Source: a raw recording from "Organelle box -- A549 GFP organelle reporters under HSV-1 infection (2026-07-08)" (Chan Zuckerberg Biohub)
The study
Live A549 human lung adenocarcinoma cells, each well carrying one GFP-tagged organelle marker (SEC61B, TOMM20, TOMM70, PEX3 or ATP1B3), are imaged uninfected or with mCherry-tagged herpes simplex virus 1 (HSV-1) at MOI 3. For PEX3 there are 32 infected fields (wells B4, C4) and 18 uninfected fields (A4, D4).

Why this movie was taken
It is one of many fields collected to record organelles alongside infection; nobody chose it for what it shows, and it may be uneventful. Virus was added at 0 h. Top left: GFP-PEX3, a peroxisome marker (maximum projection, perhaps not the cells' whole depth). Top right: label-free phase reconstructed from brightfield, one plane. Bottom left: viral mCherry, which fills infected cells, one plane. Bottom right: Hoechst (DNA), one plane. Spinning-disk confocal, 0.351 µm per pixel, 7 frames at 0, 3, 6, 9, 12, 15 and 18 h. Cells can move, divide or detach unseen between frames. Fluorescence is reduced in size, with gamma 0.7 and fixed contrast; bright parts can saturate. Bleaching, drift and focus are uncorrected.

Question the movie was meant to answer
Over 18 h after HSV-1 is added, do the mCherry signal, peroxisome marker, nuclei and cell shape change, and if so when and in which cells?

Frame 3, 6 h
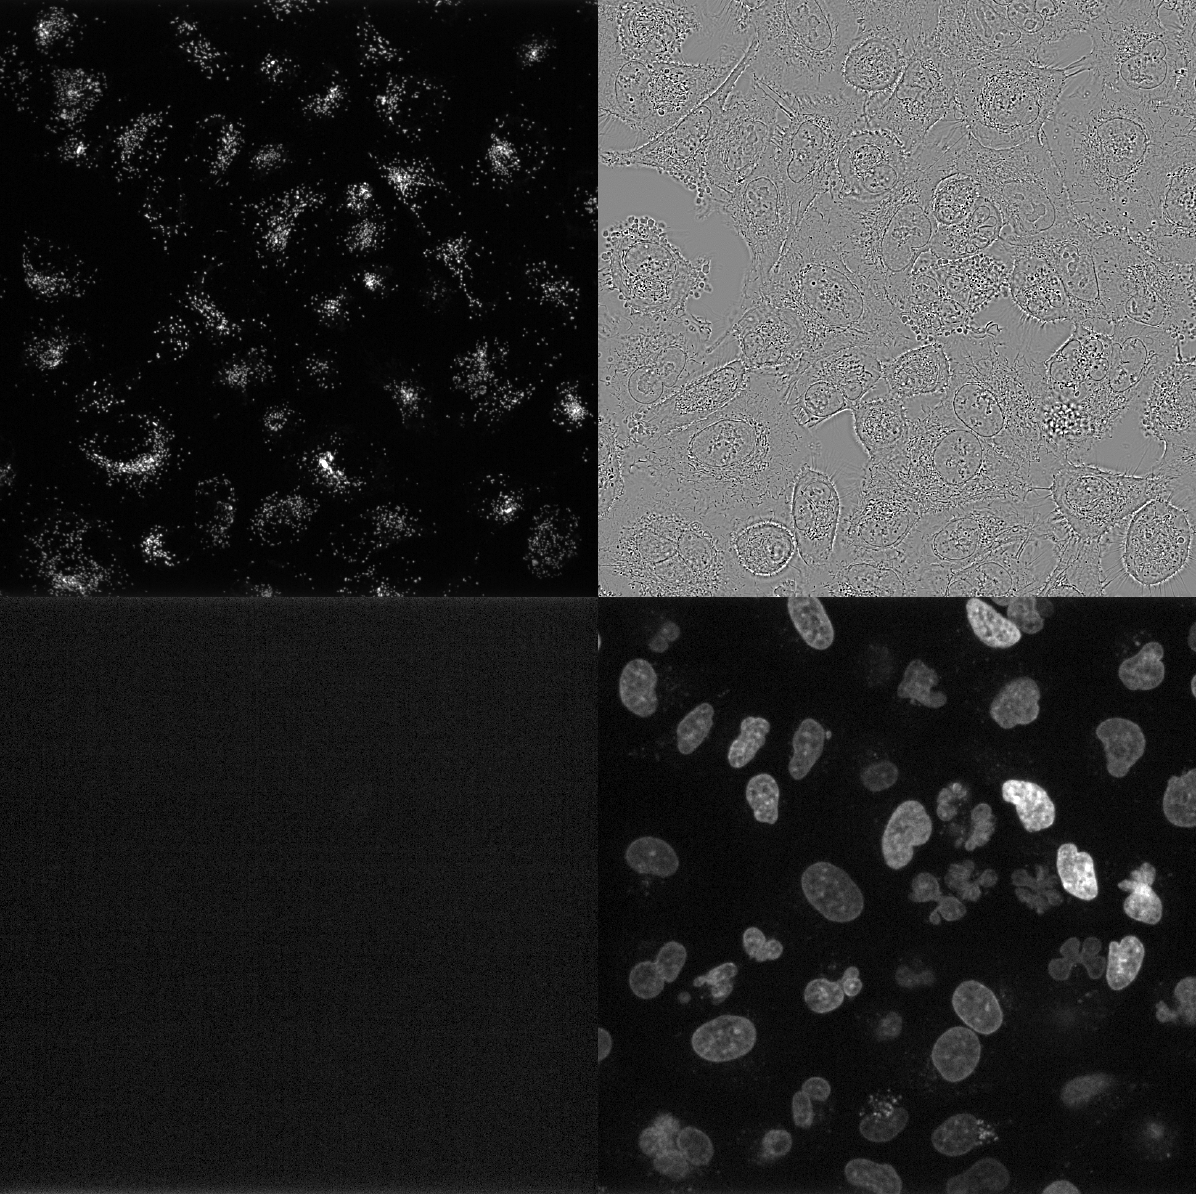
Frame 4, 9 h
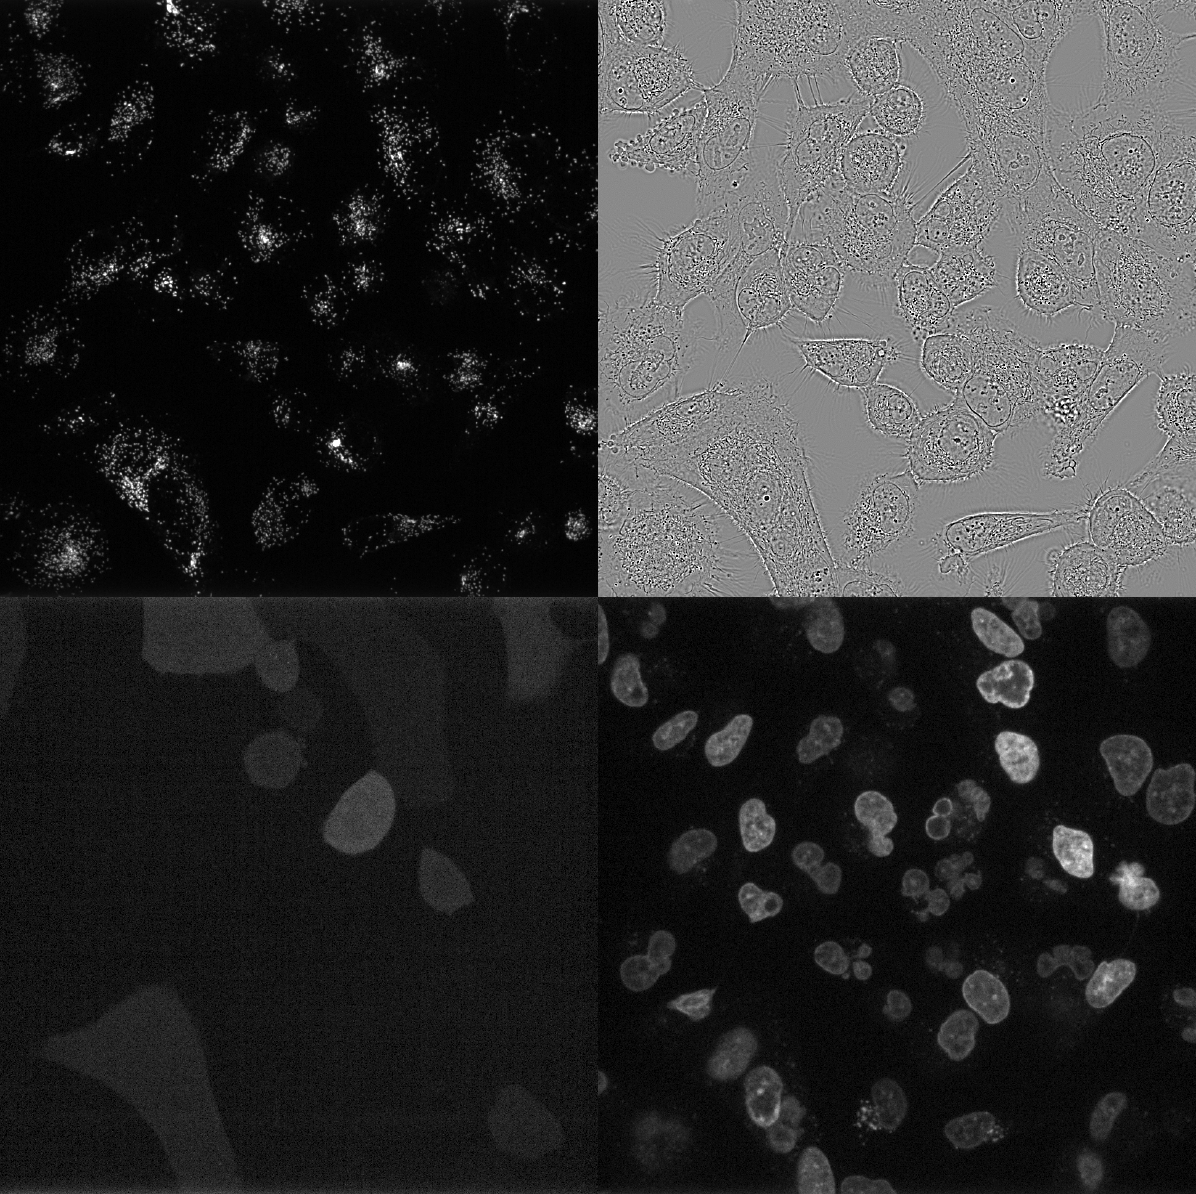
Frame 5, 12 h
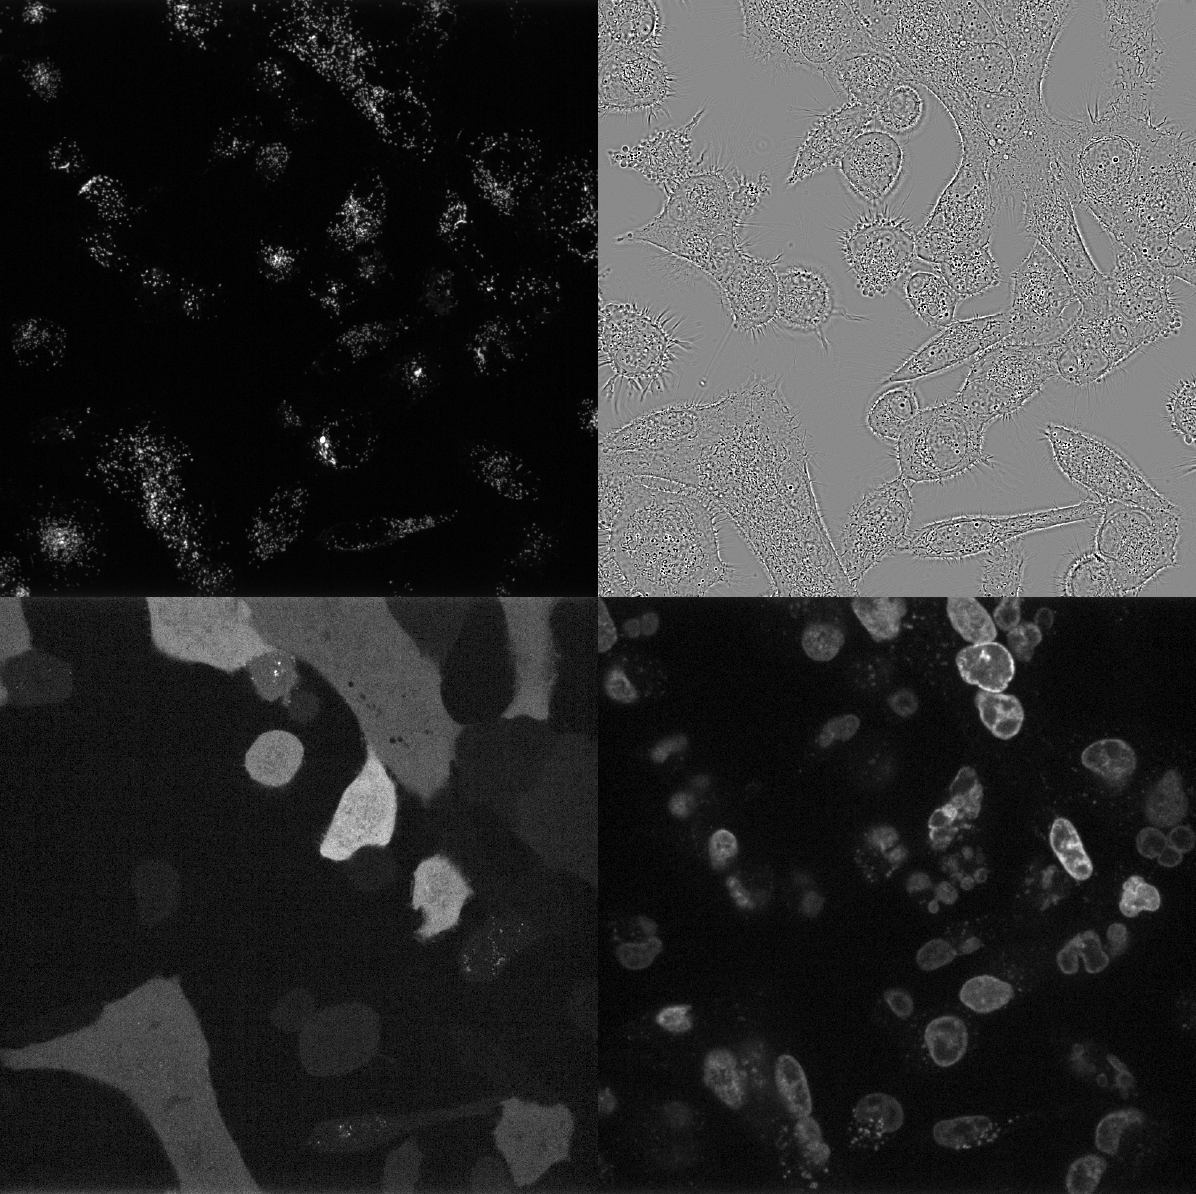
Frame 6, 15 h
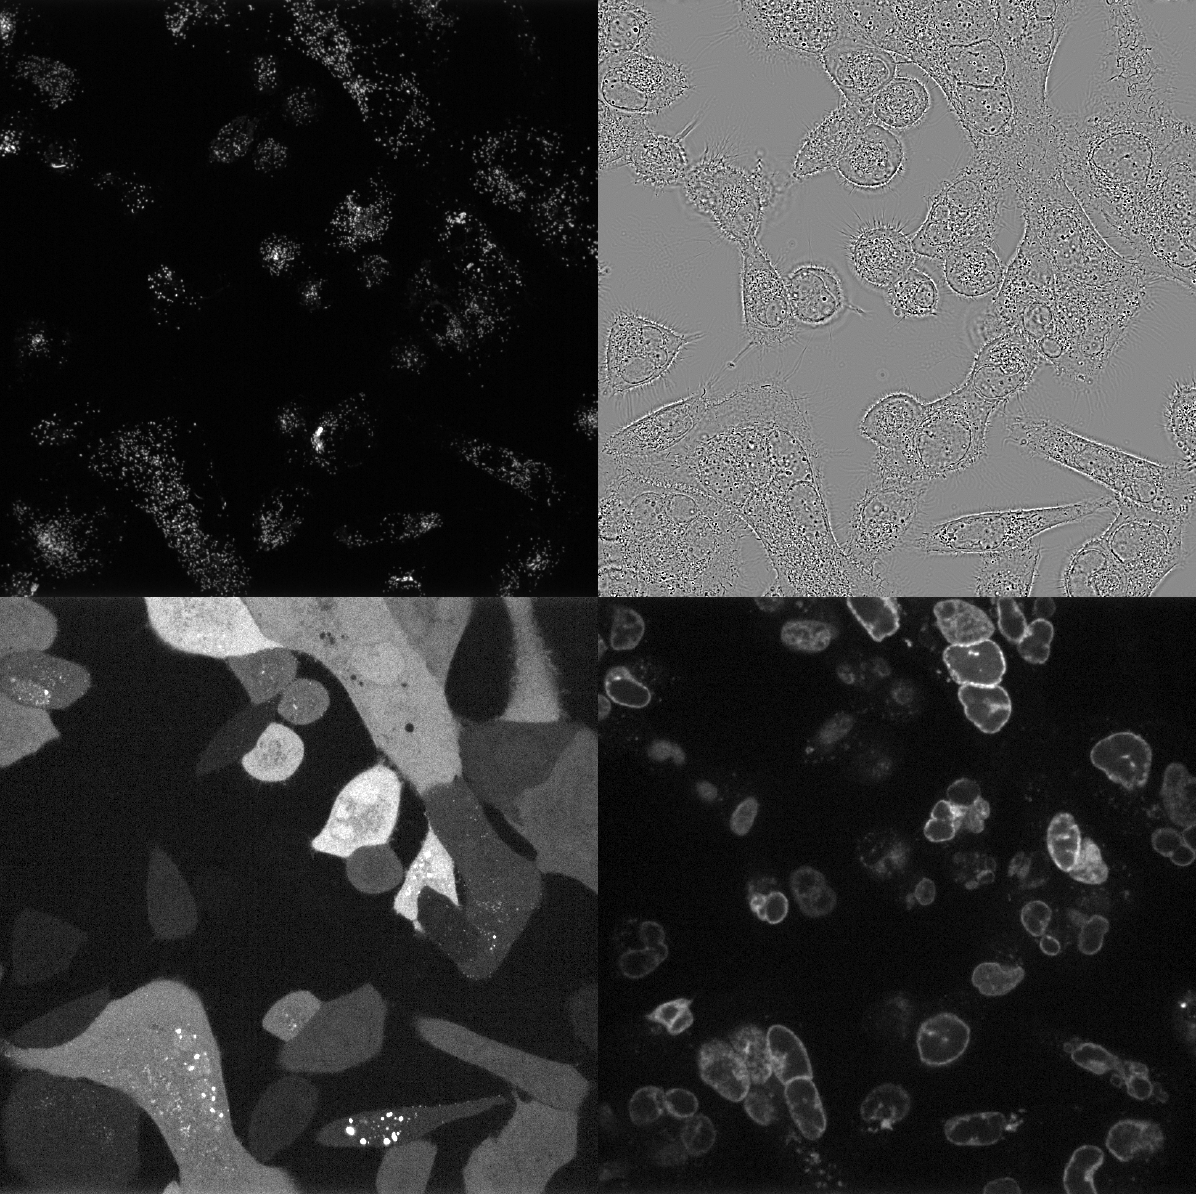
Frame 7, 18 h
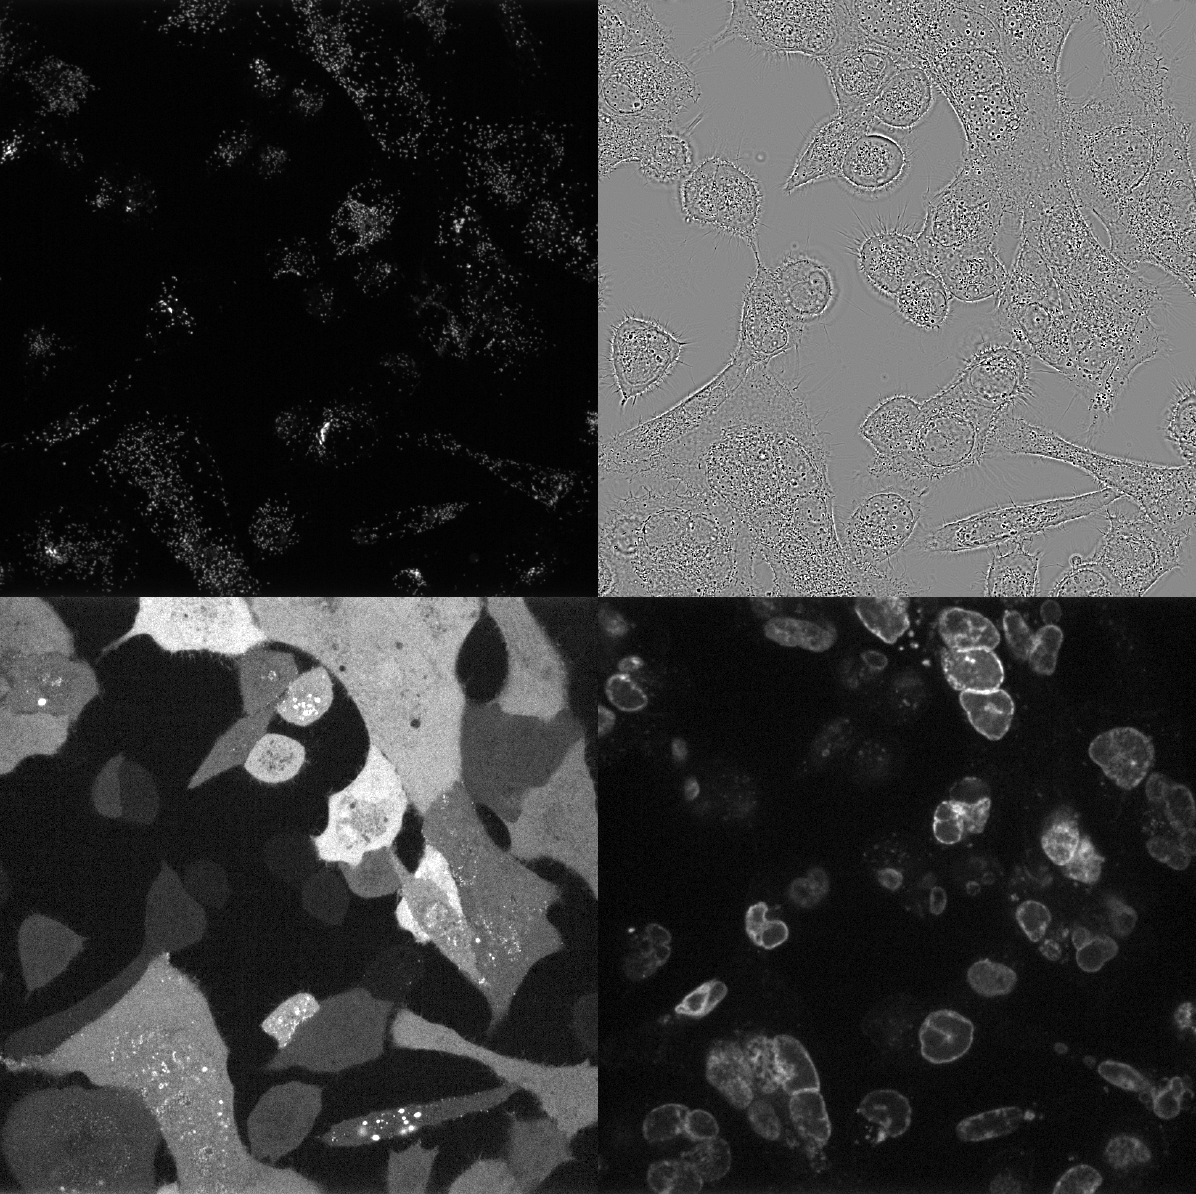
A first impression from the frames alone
Two large infected cells may be small local syncytia in a layer that otherwise does not fuse. Seen: from 9 h each cell shows one continuous, even mCherry territory containing several nuclei, and by 15-18 h those nuclei are clustered and DNA-rimmed together. At 6 h, before clear mCherry, the nuclei there seemed to lie in separate cells. Sharp mCherry steps persist between most other neighbours. Known: HSV-1 glycoproteins can drive cell fusion, usually limited with non-syncytial strains. Inference: fusion happened in a few places before or around reporter onset, so mCherry then rose in a shared cytoplasm. The alternative is cells already multinucleate from failed division, since one cell held four nuclei at 0 h, or overlapping cells.

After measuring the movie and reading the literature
A few herpes-infected lung cells probably merge
In 2 of 4 infected fields, 3 large infected cells came to hold several nuclei in one shared, evenly coloured territory between 6 and 9 hours, most likely because neighbouring cells merged, although no membrane marker was present to prove it.

The decisive tests cannot be run: there is no membrane marker, no second cell colour, and only one frame every 3 h. What follows rests on outlines, mCherry and nuclei.

Herpes simplex virus carries proteins that can fuse cell membranes, but fusion rarely occurs in HSV-1 infections; PMC5962101 says so and induces it with a drug. Here 3 large territories, in 2 of 4 infected fields from two wells, have a history that suggests fusion.

The clearest is the lower-left cell. At 6 h phase shows a flat cell beside a narrow and a rounded cell, both clearly outlined. At 9 h those outlines are gone and several nuclei share one territory. mCherry is even across it (CV 0.16 at 9 h, 0.10 at 12 h), while the touching neighbour is at background. The nuclei then gather. One nucleus at 9 h has no traced origin.

At the top, three nuclei 82 and 101 px apart at 6 h lie in one even territory at 9 h (CV 0.05) and later touch. Their separation into cells at 6 h is less clear. A flanking cell had 5.8-fold less mCherry at 12 h, 1.7-fold less at 15 h and an equal level at 18 h. Equal levels occur by chance in 6.6% of pairs in this field, so this is only a hint.

In C4_14, separate nuclei and peroxisome clouds at 6 h become one territory at 9 h, with at least eight nuclei by eye at 18 h; a neighbour's nucleus may enter between 12 and 15 h. Two other infected fields are ambiguous. Two uninfected fields, viewed at three times, show binucleate cells but no such gathering; lacking mCherry, they cannot be tested in the same way.

Against the reading, an automatic count of nuclear clusters did not separate infected from uninfected fields. How often fusion happens is therefore unknown.

mCherry, Hoechst and phase are single planes, so projection could not have made a shared mCherry territory. The GFP is a maximum projection and could merge stacked peroxisome clouds, so it is weak evidence. Three-hour sampling could hide cells sliding or detaching; this is the main rival. Failed division is less likely, since the four-nucleus cell seen at 0 h is another cell.

I put fusion in at least one named cell at 78%. That the virus causes it is inferred. HSV fusion is known; what is left as new is a few likely cases followed live in A549 cells, with later absorption only suggested.

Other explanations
Unseen movement: the outlined cells left or detached, and others slid in or lay over the flat cell, within a 3 h gap (about 12%). For: the rounded cell is the kind that could detach, and one 9 h nucleus has no traced origin. Against: the nuclei lie in one Hoechst plane and one even mCherry plane.
Already multinucleate from failed division (about 8%; more likely for the top cell than for the lower left). For: cells with two nuclei are common in uninfected wells and a four-nucleus cell exists at 0 h. Against: separately outlined bodies at 6 h, lower left; the four-nucleus cell is another cell.
Separate cells with equal mCherry, the membrane invisible: within the 2% remaining for both cells together. Equal levels do occur, in 2.2-6.6% of territory pairs within 5% at 18 h (6.6% in the main field), so the late top event is weak evidence taken alone.
Display or segmentation artefact: also within that 2%; values were linearised and known neighbours keep steps in the same frames.

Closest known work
Nearest opened: PMC5962101 (passages read). It says cell fusion rarely occurs in HSV-1 infections, and that strains KOS and 17 form syncytia in salubrinal-treated Vero cells, scored at 12-18 h, MOI 0.5-3. Same: HSV-1, similar dose and hours, multinucleate fused cells. Differs: drug-induced, other cell lines, fixed staining with a membrane-junction marker. Left as new: a few likely fusions followed in live A549 cells, with no drug mentioned in the record.
PMC10892784 (passages read): gB, gD and gH/gL suffice for cell-cell fusion; strain ANG gB is hyperfusogenic. Mechanism; not this cell type or time course.
PMC7948757 (opened for fusion terms only): live reporter HSV-1; no syncytium passage found.
PMC11496782 (opened for fusion terms only): label-free imaging; no HSV or syncytium passage found.
PMC8402672 (abstract only): multinucleated giant cells in HSV-1 skin lesions.
PMC3131258 and PMC2453120 (abstracts only): syncytial oncolytic HSV-1.

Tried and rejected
Against the reading: the automatic count of touching nuclear clusters did not separate infected from uninfected fields. Largest cluster at 0 h and 18 h: main 4 and 7, B4_13 3 and 4, C4_14 4 and 6 (already 6 at 3 h), C4_3 4 and 5; uninfected D4_8 3 and 5, A4_3 2 and 3. Clusters of three or more at 18 h: 10, 3, 7, 3 infected; 3, 2 uninfected. It splits lobed nuclei and joins mere neighbours, and has no validated positive, so it neither supports nor refutes fusion. Fields were not matched for density (53-65 nuclei at 0 h infected, 35-47 uninfected).
Territory area (C4_14 about 5,100 µm2 at 18 h) is weak support: field medians of 283-389 µm2 are pulled down by fragments, and one 5,283 µm2 'territory' in B4_13 is background.
B4_13: one large nucleus at 9 h becomes several rimmed lobes at 12-18 h; may be lobing, not counted. C4_3 left edge: several nuclei share a territory at 18 h, history unresolved.
Drift was at most about 14 px per interval by phase correlation and would move nuclei together, not towards each other.

